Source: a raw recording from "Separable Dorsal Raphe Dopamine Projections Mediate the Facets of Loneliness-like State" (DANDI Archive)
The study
The authors ask how dopamine input from the dorsal raphe and social isolation affect the way central amygdala neurons represent social and non-social stimuli. Mice were imaged group-housed, with or without red light on the dopamine axons, and after 24 h of isolation.

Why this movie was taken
It is one of many sessions, not chosen for what it shows, and may be uneventful. Male DAT-Cre mouse C409 (P138, intermediate rank) had been isolated for 24 h; its dorsal raphe dopamine neurons express ChrimsonR, but the red light was off. A head-mounted one-photon microscope views central amygdala through a GRIN lens while the mouse moves freely in a three-chamber arena. Neurons express GCaMP7f (brighter when active). Left: spatially filtered fluorescence. Right: same field, each pixel minus its 25th percentile in the clip, on a much narrower scale, so noise is amplified. The outer ring is the lens rim, which can flicker with motion; dark halos round active cells come from the filter. The clip lasts 59.7 s (200 frames, 0.3 s apart, each averaging 6 raw frames), starting 8.4 min into a 16 min session, by protocol with a juvenile mouse and an object present. Approach times and scale are not given. The authors had band-pass filtered and motion-corrected it.

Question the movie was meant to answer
Does fluorescence in this field change during this minute, and if so where, when and how?

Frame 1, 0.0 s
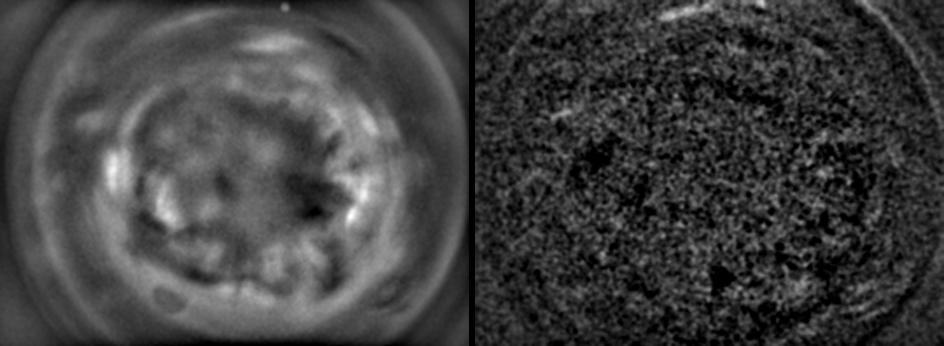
The central amygdala is mainly a network of GABAergic neurons that inhibit one another and project to brainstem and hypothalamic targets controlling arousal, defence and approach. Dorsal raphe dopamine axons innervate it, and in other work these dopamine neurons became more responsive to social contact after isolation and promoted sociability [PMC4752823]. Here the axons carry ChrimsonR but the red light is off, so any dopamine release is the isolated mouse's own. The session asks how amygdala neurons represent a juvenile and an object. When a neuron fires, calcium enters and GCaMP7f brightens within a fraction of a second. It then fades as calcium is cleared: in other neurons the signal halves in about 0.1 s after one or a few spikes in cerebellar boutons [PMC12045362] and about 0.28 s in fly visual neurons [PMC10060165], so only sustained firing should hold it up for seconds.

At this moment the neurons show no clear bursting: the baseline-subtracted view is mostly fine grain, with only weak, diffuse patches in the lower tissue and no distinct cell-sized signal. The bright patches around the margin of the tissue in the filtered view are probably standing fluorescence from resting GCaMP and out-of-focus tissue, since they have little counterpart after subtraction. A few compact areas sit at or below their own low baseline, so the cells there may be quiet now, or a neighbour's filter halo may be darkening them. The streaks near the lens rim more likely reflect motion than firing.

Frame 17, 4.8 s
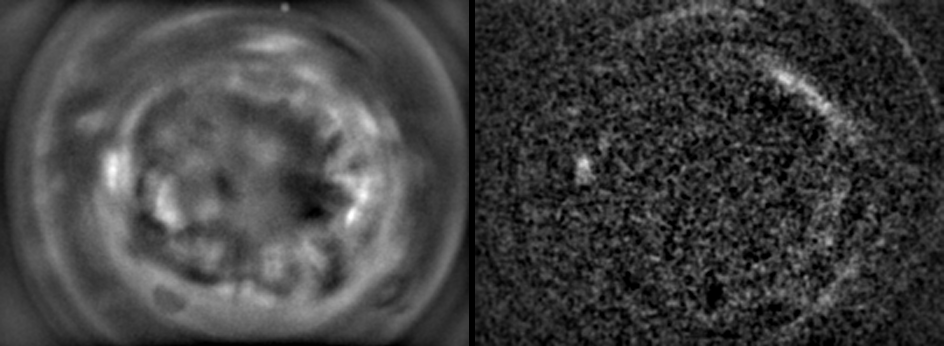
One small site, probably one or two neurons or a patch of out-of-focus label, becomes brighter while most of the network stays quiet. Near the left tissue margin, a weak compact signal appears by about 3.0-3.3 s. From 3.6 s a stronger one forms just beside it, and it is still at full strength at 4.8 s. A rise within about half a second fits calcium entry. Holding steady for over a second, where GCaMP7f should already be falling after a single brief burst, would need continued firing. The offset between the two spots suggests neighbouring cells active in succession, although a soma and its process could look similar.

The stronger spot lies on the outer edge of a standing bright patch, so a small tissue or focus shift could contribute. It is already strong at 3.9 s, when the margin arcs are weak, which favours firing, but it persists as the upper-right arc returns. That long arc brightens around 1.5 s, fades, then returns farther along the margin from about 4.2 s, more like motion or out-of-focus light than a cell. What drove the left signal, including any encounter with the juvenile, cannot be told here.

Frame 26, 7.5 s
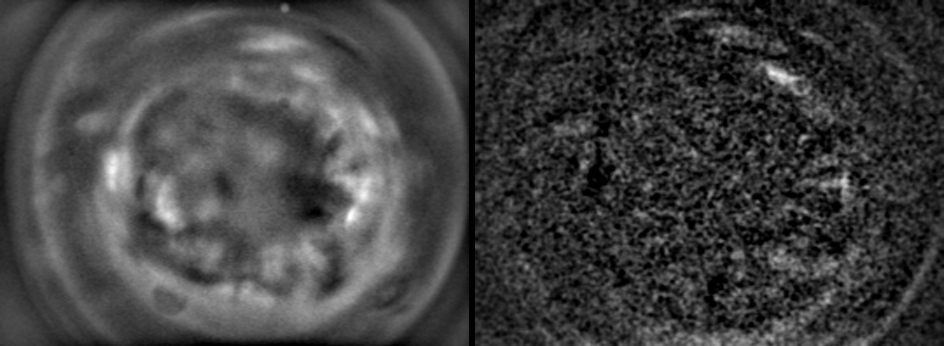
The central amygdala network stays mostly quiet, with no new, clearly cell-like burst. The left-margin signal fades through 5.7-6.0 s and is lost by 6.6 s, a decay compatible with calcium clearance. However, at 5.4 s it runs into a faint arc along the tissue edge, and at 7.2 s a bright sliver returns beside a dark band, then gives way to darkness at 7.5 s. Such a pairing on a bright patch points to tissue displacement, so my earlier preference for firing there was too strong; firing and motion both remain possible.

The long upper-right signal peaks in extent around 5.4-5.7 s, then shrinks toward a compact upper end that persists to 7.5 s on a standing bright patch. Slow, out-of-focus calcium activity could contribute to that remnant, but a focus change is as likely. Thin stripes on the right-hand bright tissue at 7.2-7.5 s change shape between frames and probably reflect brain movement, perhaps as the mouse moves, rather than recruited neurons.

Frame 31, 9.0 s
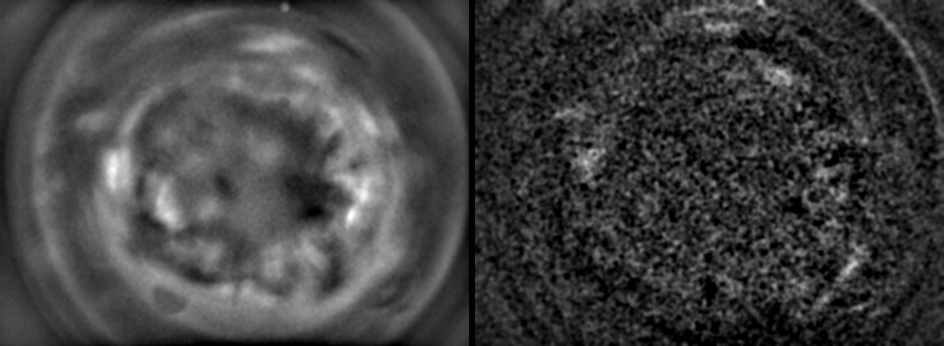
The central amygdala neurons stay mostly quiet, and the late brightening looks more like tissue movement than a burst. At 7.8-8.1 s most of the field settles to fine grain. The left-margin signal then returns as a sliver at 8.4 s and broadens by 8.7 s, when a diffuse patch on the right-hand bright tissue and a streak at the lower right margin also appear. By 9.0 s the right patch has broken into bright and dark pieces and the lens rim is lit too. Near-simultaneous changes along opposite margins fit a shift or focus change, perhaps as the mouse moves, although a weak burst at the left site could be mixed in.

One compact area in the lower tissue behaves differently: it lies below its baseline from the start of this interval through 8.4 s, clearest at 8.1 s while the field is steady, and starts to recover by 9.0 s. The same spot was just as dark through much of the first 4 s. A cell that is simply at rest explains this without special inhibition, because a baseline taken as the 25th percentile can sit above the resting level of a cell that is often active; a filter halo is less likely with no bright neighbour. The upper-right remnant persists, still ambiguous.

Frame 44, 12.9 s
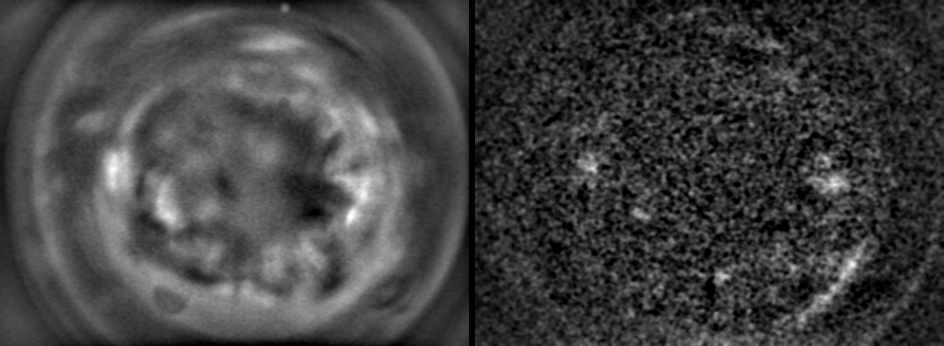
A small lower-tissue neuron becomes intermittently active, and several other compact sites brighten together at the end. The lower site leaves its dark resting state and shows brief compact signals at 9.3-9.9 s, 11.1-11.4 s, 12.0 s, where it is brightest so far, and again at 12.9 s. Each lasts one to three frames, short enough for a few spikes reported by GCaMP7f. The lens rim is lit at 12.0 s and the spot shifts slightly, so movement may shape individual flickers, but the repeated return to one place favours a cell.

The left-margin signal fades through 9.6-10.2 s, turns partly dark by 10.8 s and returns at 12.3-12.9 s. The right-hand tissue gains a diffuse signal at 12.3 s that condenses into a brighter, cell-like spot by 12.9 s, when a small spot also appears on the inner left patch. Rapid calcium entry into several neurons sharing an input could do this. However, these spots lie on standing bright patches, and the lower-right arc lengthens at the same moment, so a focus change remains a strong alternative. The right-hand spot is the better firing candidate, because it is compact rather than split into bright and dark pieces as at 9.0 s; a decay at a fixed place would support that.

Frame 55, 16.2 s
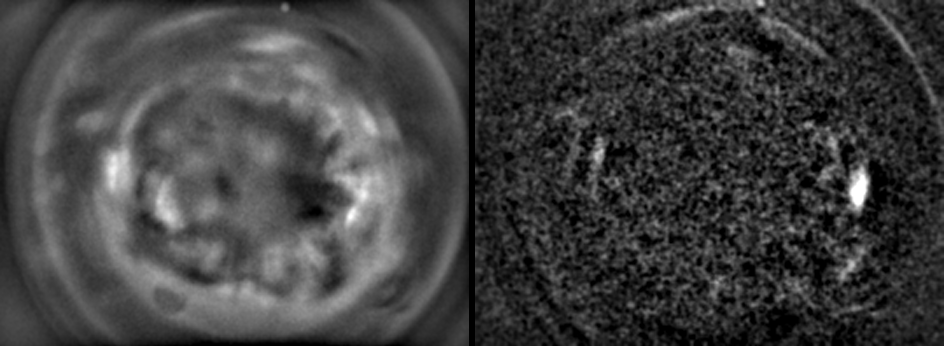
The lower-tissue neuron probably fires several short bursts, and a site at the outer edge of the right-hand tissue begins a vigorous one. The lower signal is strong by 13.5 s, dips sharply at 13.8 s, peaks at 14.1 s, dims and slides along its axis at 14.4 s and is gone by 15.3 s. It then flashes again, compact and bright, at 15.9 s and is weak by 16.2 s. Such on-off changes over 0.3-0.6 s suit brief spiking read out by a fast indicator, and favour the intermittently active cell I suggested before. The spot jitters slightly, so movement may add to the dips.

The right-hand tissue is harder to read at first. Its earlier spot splits into streaks at 13.5 s, brightens again at 14.1-14.4 s and partly fades by 15.0 s, so my preference for firing there at 12.9 s is weakened. A separate signal then forms farther out at 15.6 s and is already beyond the display range at 15.9 s, while the lens rim is nearly dark; the rim lights only at 16.2 s. A rise within about 0.6 s, before the visible movement, suggests a burst. The surrounding tissue shifts far too little to make so bright a spot sideways, though a focus change remains possible. Decay at a fixed site would favour firing.

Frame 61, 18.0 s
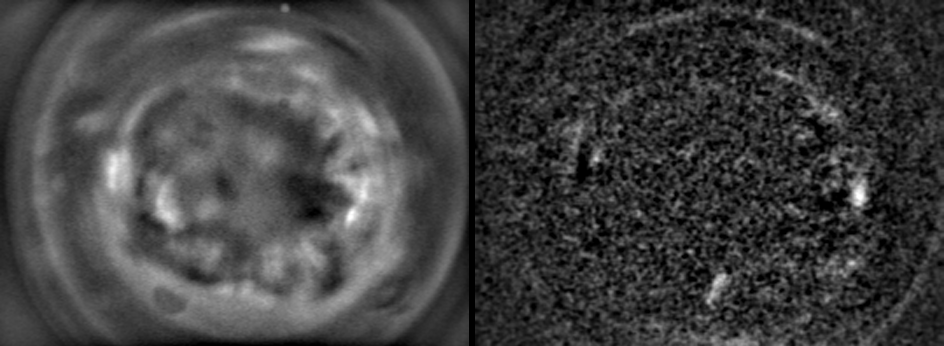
A neuron, or a tight cluster, at the outer edge of the right-hand tissue probably did fire a vigorous burst. Its signal stays strong at 16.5-16.8 s, then dims by 17.1-17.4 s and is smaller, but still clear, at 18.0 s. This is the decay at a fixed site that I said would favour firing, and it is compatible with gradual calcium clearance. The site also keeps its place through 17.1 s, when streaks across the right-hand tissue and a bright rim indicate brain movement. A slowly relaxing tissue shift could still add to it, since a dark area remains on its inner side.

A second, smaller signal in the lower tissue, faint at 16.8 s, is distinct by 17.4 s and elongates by 18.0 s. This is probably another small burst, perhaps from the earlier lower cell or a neighbour; the stretched shape could be a process, a second cell or movement. On the left, paired thin streaks flank a darkening band, which looks more like displacement than firing.

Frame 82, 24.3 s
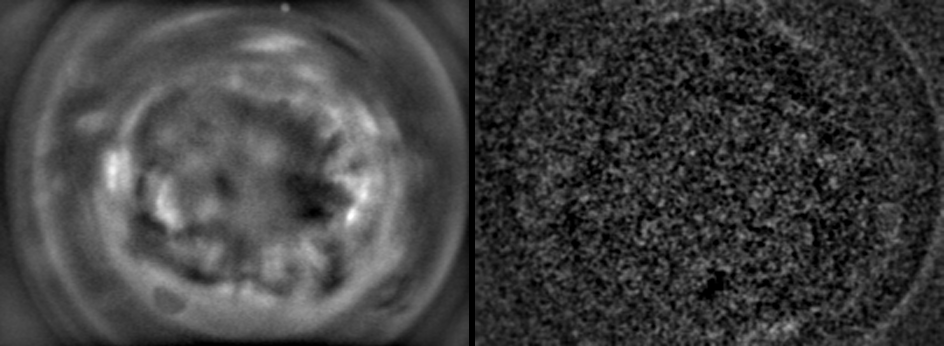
The lower-tissue neuron probably fires repeatedly. Its signal is nearly absent at 19.2 s, rises to one of its brightest levels at 19.8 s, stays raised through 21.0 s, brightens again at 21.3-21.6 s, drops at 21.9 s and flashes once more at 22.8 s before it is lost by 23.4 s. A raised level for about 2 s suggests several bursts rather than one, and the repeated return to the same place strengthens the case for an intermittently active cell. From 23.4 to 24.3 s the site is dark, which probably just means rest: in a cell this active the baseline can sit above its resting calcium.

The outer right-hand signal dims steadily and is weak by 21.0 s, halving in roughly 2.5 s. This supports the earlier event, but is slow for GCaMP7f alone, so continued firing or slow tissue relaxation must contribute. A separate compact spot just inside it is bright at 21.9-22.5 s, fainter at 22.8 s and gone by 23.1 s, perhaps a neighbouring cell. Most of its fall comes before the widespread streaks at 23.4 s, so movement does not hide it.

The left-margin patch darkens most around 19.5-21.0 s without a clear bright partner, so a focus change or lower calcium fits better than simple sideways displacement. At 24.3 s the network looks quiet.

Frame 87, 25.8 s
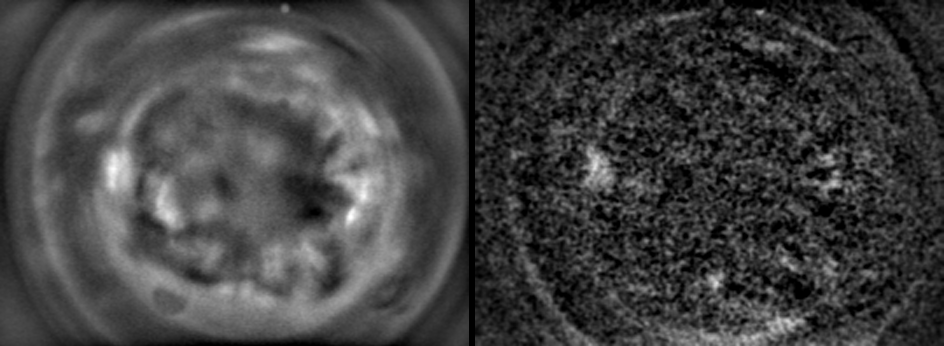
Neurons at the left margin may fire together, although a local focus change is about as likely. The main signal appears at 24.6 s, strengthens by 24.9 s, peaks around 25.2 s and is only modestly dimmer at 25.8 s. A weaker signal toward the tissue centre rises over the same frames, peaks at 25.2 s and fades sooner. Their near-synchronous rise could reflect shared input, or one cell and its process.

Rim streaks accompany the onset, so movement may contribute. However, the signal is strongest when the rest of the field is steady, it is broad, and it has no dark partner band: the whole standing patch brightens by about 3-4% with almost no displacement. This rules out a simple sideways shift, unlike the earlier left-margin slivers. It does not rule out focus, because the weaker signal lies on a second standing bright patch, and two such patches brightening in step is also what a change of depth could produce.

The lower-tissue site goes from below baseline at 24.3 s through a faint signal at 25.2-25.5 s to a compact one by 25.8 s, perhaps the same cell firing again. The right-hand spot at 25.5 s breaks into streaks, so it is less certain.

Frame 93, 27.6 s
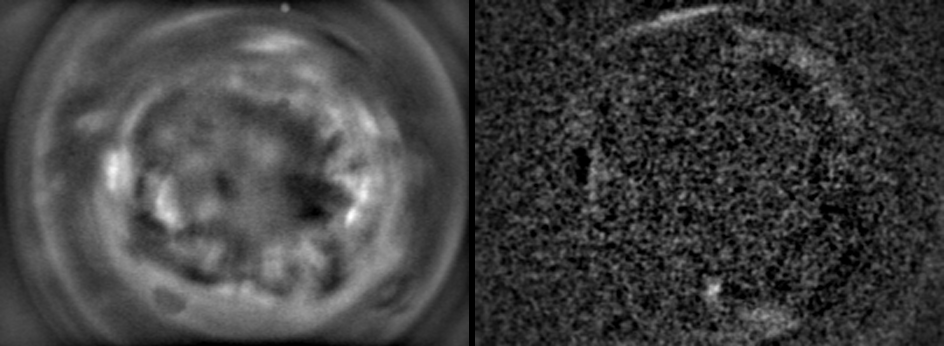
The lower-tissue neuron probably fires another burst, one of several already in this clip. Its signal builds from 25.8 s, is strongest and elongated at 26.7-27.0 s, weakens sharply at 27.3 s and is compact again at 27.6 s, slightly displaced along its long axis. The repeated return to one small site while its surroundings stay flat favours an intermittently active cell. A fall by about half in 0.3 s is within reach of GCaMP7f, whose signal halves in 0.1-0.3 s after brief firing in other neurons, so calcium clearance can explain the dip. The displaced return suggests either a second compartment of the cell or a small position shift.

The left-margin signal fades over about 2 s, as calcium clearance after continued firing could produce, but narrows to a streak at 26.7 s. By 27.6 s it is a thin sliver beside a dark band. Displacement therefore contributes at least to this late phase, and the grouped burst there stays uncertain. The growing arc along the upper margin and the new diffuse upper-right band at 27.6 s also fit a slow tissue or focus shift, while the right-hand spots fade.

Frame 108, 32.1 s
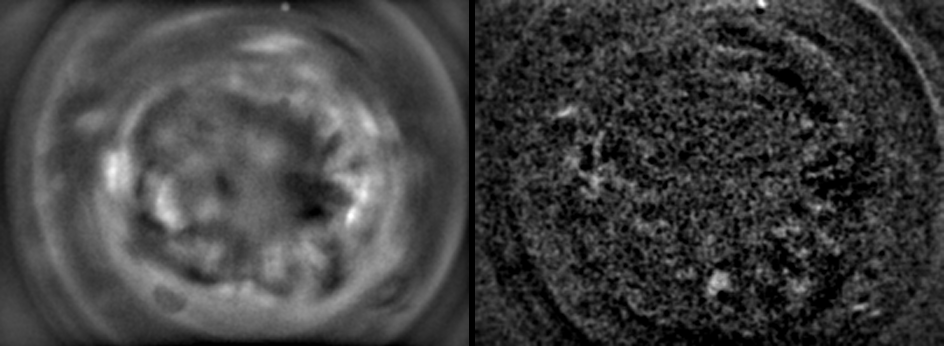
The lower-tissue neuron keeps switching on and off. Its signal at 27.6 s weakens by 27.9 s and is dark by 28.2 s. It is bright again at 28.8-29.1 s, gone at 29.4 s, back at 30.0 s, weak at 30.6 s, then clear from 30.9 s and still bright at 32.1 s. Losses within 0.3-0.6 s are fast but possible for GCaMP7f after a few spikes, and the dark moments need not be true undershoots, since the baseline of such an active cell can lie above rest. The drops at 28.2 and 29.4 s come while the field is steady, so visible movement does not explain them, although a small focus shift at this site could still contribute. The steadier signal at 30.9-31.5 s, with the rest of the tissue quiet, is the best evidence of firing here.

No other neuron shows a convincing burst. The left-margin sliver and its dark partner persist through 29.1 s, supporting displacement. A bright segment along the upper-right margin peaks at 29.4 s and weakens by 30.3 s; its arc shape on the tissue edge suits a focus change better than a cell. At 32.1 s, mixed bright and dark fragments on both sides, with a lit rim, point to brain movement, which may also enlarge the lower signal.

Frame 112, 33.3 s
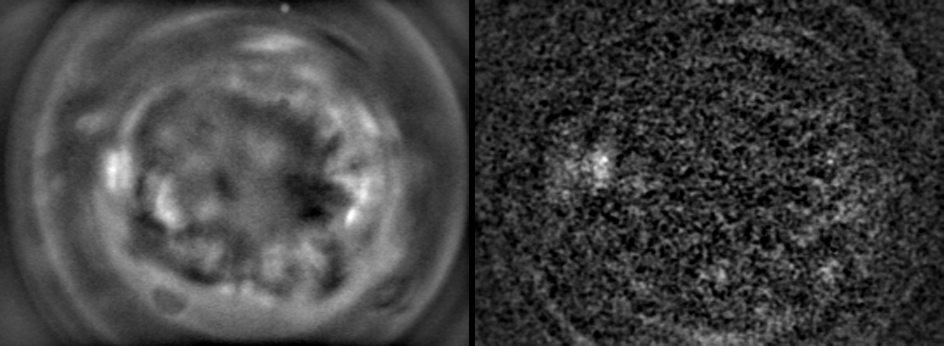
The lower-tissue neuron probably does hold raised calcium here, with movement distorting its signal. The signal shrinks to a thin streak at 32.4 s and partly returns at 32.7 s, while streaks and rim light show the brain is moving. At 33.0 s the field settles to even grain, yet this site stands out, small and bright. A purely displaced edge should have faded with the other motion signs, so real activity gains support. It dims by 33.3 s to a weak spot, a fall that calcium clearance after brief firing could produce, though a focus change may add to it.

The left-margin cells may now be starting a burst: a faint, diffuse signal at 33.0 s becomes a bright compact spot by 33.3 s, with a weaker glow on its outer side. It is broad and lacks the dark partner band of the earlier slivers, which favours calcium entry. However, the right-hand tissue also brightens diffusely and the rim faintly reappears, so a focus shift remains possible; a decay over the next second or so would favour firing.

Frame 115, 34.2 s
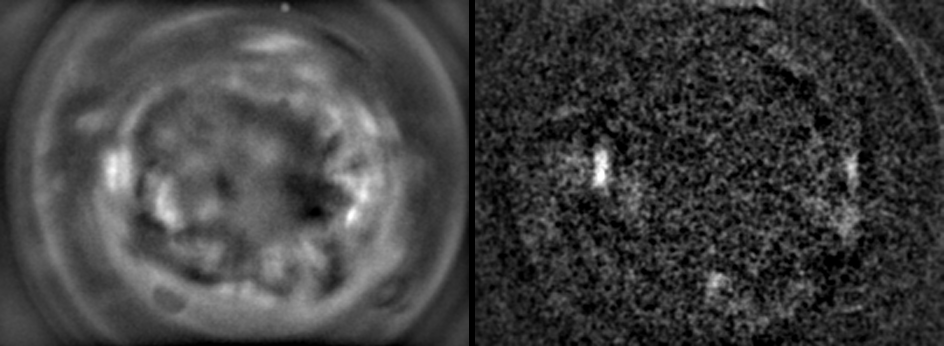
The lower-tissue neuron probably fires another short burst. Its signal rises from weak at 33.3 s to bright and compact at 33.6 s, when streaks and a lit rim show brain movement, but it remains clear and slightly broader at 33.9 s after the field steadies. It has dimmed, without vanishing, by 34.2 s. This fade, slower than several before it, suggests some continued firing.

The left-margin signal does not show the decay I said would favour firing. It strengthens and narrows into a bright bar along the inner edge of the standing patch, while a weaker glow remains on the outer side. Meanwhile, the right-hand tissue flares diffusely at 33.6 s, then shrinks to a thin streak along its outer edge with a fainter patch below. A sideways shift is a poor explanation on the left: the inner edge could brighten this much only if the patch moved far more than it does, and the outer side would then have to darken, yet it brightens too. A change of focus, which could reach both margins at once, or sustained calcium in left-margin cells, remains possible; the matching right-hand flare keeps the focus change in play.

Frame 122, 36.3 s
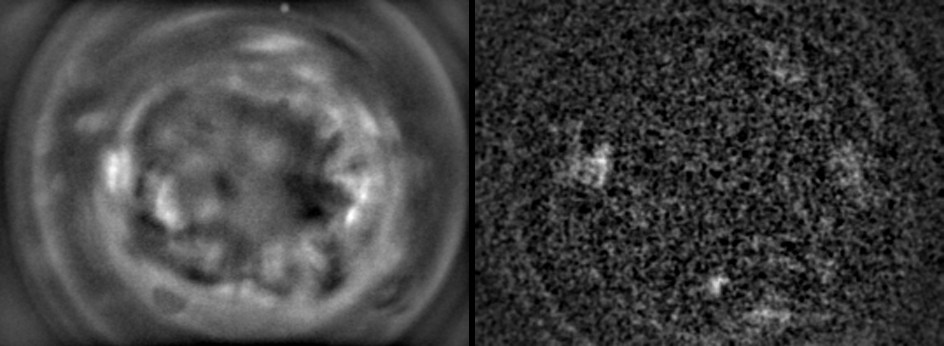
The lower-tissue neuron probably fires again on top of its fading calcium, giving one of its clearest bursts so far. Its signal jumps from dim at 34.2 s to bright and compact at 34.5 s, stays strong through 34.8-35.4 s, dims by 35.7 s and is weak but still present at 36.0-36.3 s. A rise within 0.3 s and a level held for about a second fit a train of spikes reported by GCaMP7f. The cell is also brightest while the lens rim is dark and the field steady, so movement is a poor explanation for the onset. The weaker, uneven shape at 36.0 s, when the rim is faintly lit, may include some movement.

The left-margin signal stays strong to about 35.1 s, then fades to a diffuse patch by 36.0 s. This resembles the decay I was looking for, but the right-hand streak weakens and spreads over the same period, so a relaxing focus change explains both at least as well. The faint arcs along the upper-right and lower margins are long and diffuse, more like out-of-focus light than single cells.

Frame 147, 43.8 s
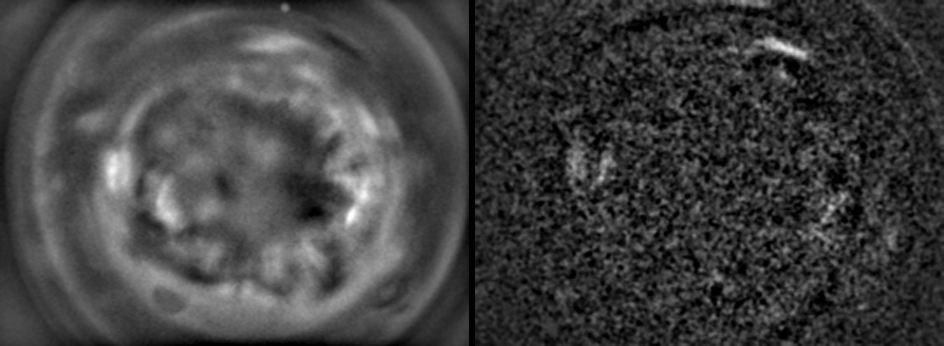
The left-margin neurons probably produce a sustained calcium event. Their earlier signal is almost gone by 38.7 s. A compact one rises from 39.6 s and is strong by 39.9-40.2 s along the inner edge; a second lobe on the outer side grows more slowly and peaks near 41.1-42.0 s. Both dim from 42.3 s and are faint by 43.8 s. The whole patch brightens by about 4-5% without moving, and the field is fairly steady at 41.4-42.6 s, which argues against a sideways shift. The lobes may be neighbouring cells or one cell and its process. Streaks and faint right-hand brightening at 39.6-40.2 s mean a focus change could have shaped the onset.

The lower-tissue neuron is mostly quiet but fires briefly at least once. A small bright spot appears for one frame at 37.2 s. A clearer, compact signal appears abruptly at 42.9 s, strengthens at 43.2 s and is nearly gone at 43.5 s, while the field is steady and the rim dark. So sharp an event fits a short burst whose calcium is quickly cleared. Between these it falls to or below baseline, and at 43.8 s it is near baseline.

A compact spot on the right-hand tissue at 38.1 s and streaks at 37.5 s, and the bright upper-right bar beside a dark band from 43.5 s, look more like movement or focus changes than recruited neurons.

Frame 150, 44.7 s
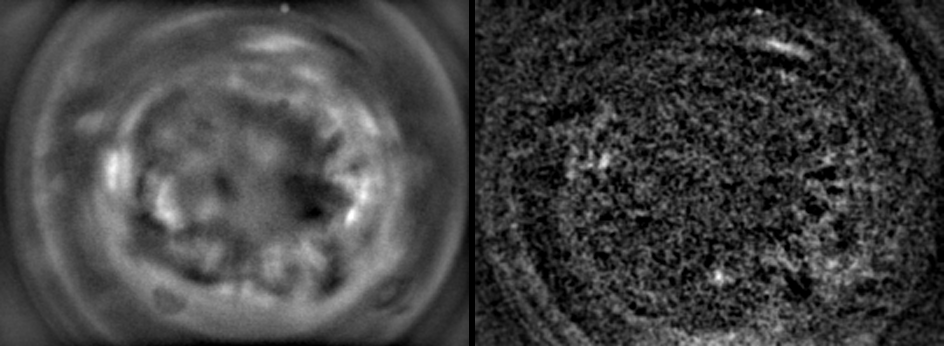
The lower-tissue neuron may be starting another burst, but brain movement peaks at the same moment. From near baseline at 43.8 s, its site shows at most a weak glow at 44.1-44.4 s and a bright, compact spot by 44.7 s. The faint rise begins before the strongest movement, and the site is one that has repeatedly brightened, so calcium entry is plausible. However, at 44.7 s the right-hand tissue breaks into bright and dark pieces and the lens rim lights up, so a shift may be sharpening the spot. A signal that outlasts the movement would favour firing.

The left-margin pair lingers weakly, perhaps as residual calcium, dimming at 44.4 s before its inner spot brightens during the movement.

The upper-right bar persists through 44.4 s, when the rim is nearly dark. Brief movement therefore does not suffice to explain it; a sustained shift or focus change fits better, and slow calcium activity there remains possible.

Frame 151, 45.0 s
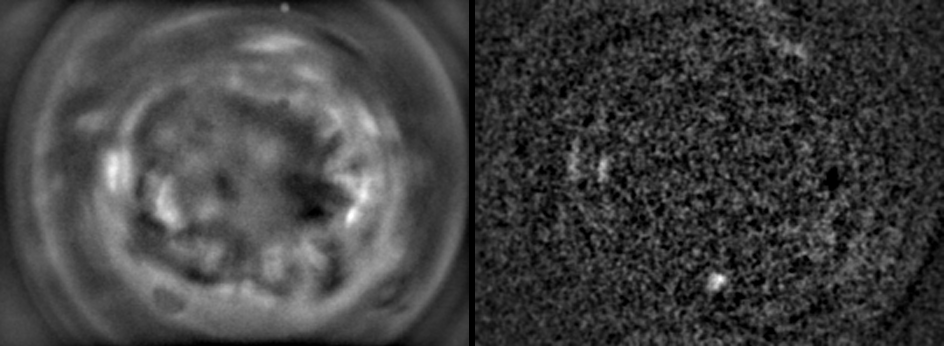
[45.0 s] The lower-tissue neuron is probably firing a real burst, because its signal keeps growing as the movement subsides. In 0.3 s the right-hand tissue loses most of its bright and dark fragments and the lens rim dims, yet this site becomes broader and brighter, forming a compact, cell-sized spot. A signal made only by the shift at 44.7 s should have faded with it. The rise from the faint glow at 44.1 s, over just under 1 s, would fit calcium building up over several spikes. The fade that would complete the case has not yet been seen.

The left-margin pair narrows to two faint parallel streaks, which could be residual calcium but look more like displaced edges. The upper-right bar shrinks sharply to a weak remnant as the field settles, so a shift or focus change now fits it better than slow calcium activity. A small dark spot remains in the right-hand tissue, probably a leftover of that shift, though low calcium is possible.

